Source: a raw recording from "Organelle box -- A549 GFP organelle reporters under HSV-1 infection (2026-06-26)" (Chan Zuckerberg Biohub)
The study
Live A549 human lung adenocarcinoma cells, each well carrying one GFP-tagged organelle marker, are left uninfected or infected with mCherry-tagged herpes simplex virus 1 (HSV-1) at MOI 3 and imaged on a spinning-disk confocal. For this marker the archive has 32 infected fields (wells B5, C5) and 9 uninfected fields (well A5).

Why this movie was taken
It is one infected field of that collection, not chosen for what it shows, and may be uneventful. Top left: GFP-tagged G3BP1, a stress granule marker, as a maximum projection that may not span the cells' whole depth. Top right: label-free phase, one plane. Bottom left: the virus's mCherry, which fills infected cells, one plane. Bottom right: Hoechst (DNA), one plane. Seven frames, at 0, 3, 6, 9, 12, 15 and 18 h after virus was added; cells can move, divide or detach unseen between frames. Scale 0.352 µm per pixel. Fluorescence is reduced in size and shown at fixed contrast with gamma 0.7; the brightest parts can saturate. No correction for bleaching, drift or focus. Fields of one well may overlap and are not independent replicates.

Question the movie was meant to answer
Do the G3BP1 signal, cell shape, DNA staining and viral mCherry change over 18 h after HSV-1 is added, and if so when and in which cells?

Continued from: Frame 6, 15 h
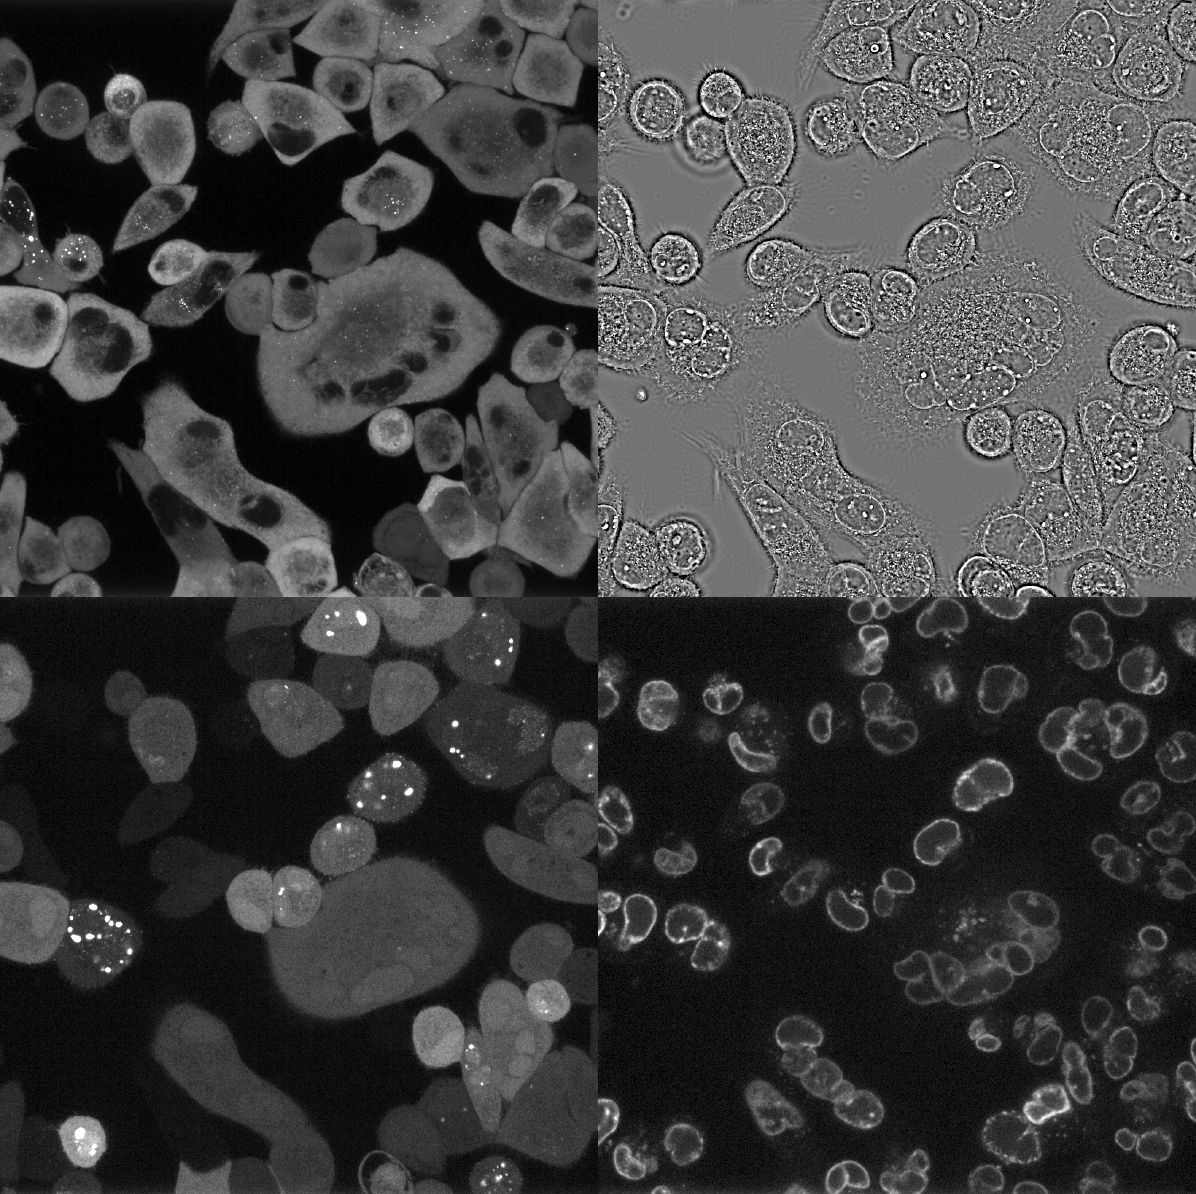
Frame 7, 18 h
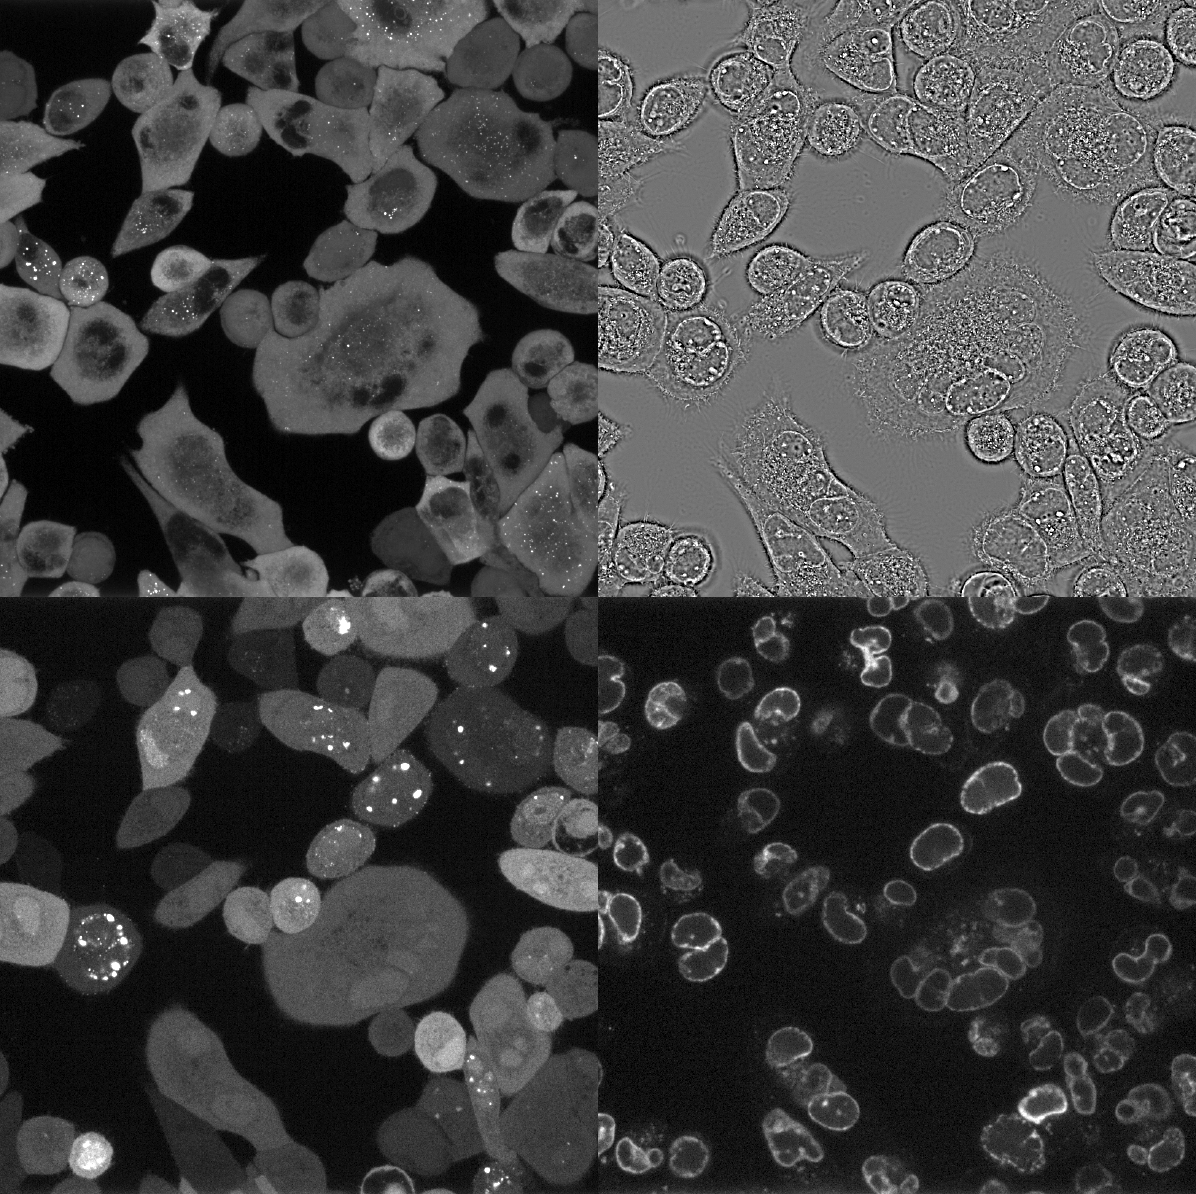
G3BP1 condensation is spreading inside infected cytoplasm, including fused cells, so advanced infection does not reliably hold granules off. The large lower-right cell, almost smooth at 15 h, has many small puncta despite its diffuse mCherry. Puncta have also multiplied in the upper-right multinucleate cell and, more modestly, in the large syncytium, while the strongly positive cell at the top keeps its many. Late double-stranded RNA may be activating PKR beyond viral control, though fusion stress or a change in focus could contribute. Other work found no stress-granule build-up with two wild-type HSV-1 strains, but late granules when the viral host-shutoff protein vhs was defective (PMC4810271), so the identity of these puncta needs testing.

The response is not uniform. The elongated fused body stays nearly smooth, and its continuous mCherry around several nuclei supports the merger. An upper-right cell with nuclear mCherry foci has lost most of the puncta it showed at 15 h while its diffuse mCherry held steady. By contrast, an elongated cell left of the syncytium keeps its granules although its mCherry has risen strongly. Granule loss therefore does not simply follow viral expression.

Infection keeps advancing: mCherry now reaches over nine tenths of the cell area, and foci have appeared or multiplied in two upper cells, one with a bright nuclear patch, probably a replication compartment or viral assembly site. DNA rims persist, and most cells remain attached, so widespread lysis has not occurred by 18 h.

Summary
G3BP1 stays dispersed while translation runs and condenses with stalled mRNA when stress signalling halts initiation; HSV-1 can both trigger and oppose this. At 0 h G3BP1 was almost smooth in a near-confluent sheet. At 3 h a few cells, and by 6 h a larger minority, had granules, the clearest in cells without detectable mCherry, and cells were retracting and rounding. Faint mCherry appeared at 6 h and covered about a quarter of the cell area at 9 h, two thirds at 12 h and over nine tenths at 18 h. From 9 h, DNA increasingly lined nuclear rims around dark interiors, consistent with replication compartments displacing chromatin. A large multinucleate cell had probably grown by fusion by 9–12 h, and several smaller mergers followed by 15 h. Granules at first favoured mCherry-negative or faint cells, as viral suppression would predict. From 12 h puncta also appeared in individual mCherry-positive cells, and by 18 h in several, while some others cleared, so any suppression was incomplete or temporary. Granule composition and translation were not measured.

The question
The movie, read against the uninfected fields, largely answers yes. All four features change. Retraction begins by 3 h and cell cover falls from 95% to 67% by 9 h; uninfected cells stay flat, spread and keep dividing. mCherry appears from 6 h. Rimmed nuclei are about 10% at 6 h, 36% at 9 h and 63% at 18 h, against none in two uninfected fields. Clusters of G3BP1 puncta appear in a few cells at 3 h and clearly by 6 h, as in two other infected fields, while uninfected fields show almost none through 18 h. They lie first mostly where mCherry is undetectable, and in more strongly positive cells by 12–18 h. Timing varies between neighbours. Diffuse G3BP1 signal falls by about a third, while uninfected fields hold steady, so bleaching alone is unlikely; thickness and focus still prevent a reading of protein loss. Infection is therefore the likely cause at the level of the well, but not proven for each mCherry-negative cell, and the uninfected fields come from one, initially sparser well. Three-hour gaps limit tracking and hide when granules form or dissolve.

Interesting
1. Fused cells differ in G3BP1 state: at 18 h the elongated one is nearly smooth, while the large syncytium has scattered puncta and an upper-right multinucleate cell has many. Infection age or viral dose could set whether shared cytoplasm condenses G3BP1. Confidence is moderate for fusion, low for cause. Minute-scale imaging with mixed membrane or cytoplasmic labels, plus a fusion-blocking gB or gD antibody, would test it.

2. mCherry forms bright foci in some cells, but stays mostly diffuse in the syncytium. About nine in ten foci lie inside nuclei, including those in a left-side cell with rim-stained DNA, so lysosomal mCherry is unlikely for most. They could be capsid-assembly sites, parts of replication compartments or nuclear aggregates. The location is clear, its meaning uncertain. Capsid and ICP8 staining would distinguish these.

3. Granules and viral expression part company in single cells. A lower-right cell lost its granules by 12 h as faint mCherry appeared; a foci-bearing cell above the syncytium, nearly smooth at 9 h, gained puncta by 12 h; and an elongated left-side cell kept its granules to 18 h as mCherry rose. The balance of double-stranded RNA against the viral PKR antagonists could differ between cells. Confidence is moderate for the tracking, low for cause. Faster imaging with phospho-eIF2α readouts and PKR knockout would test it.

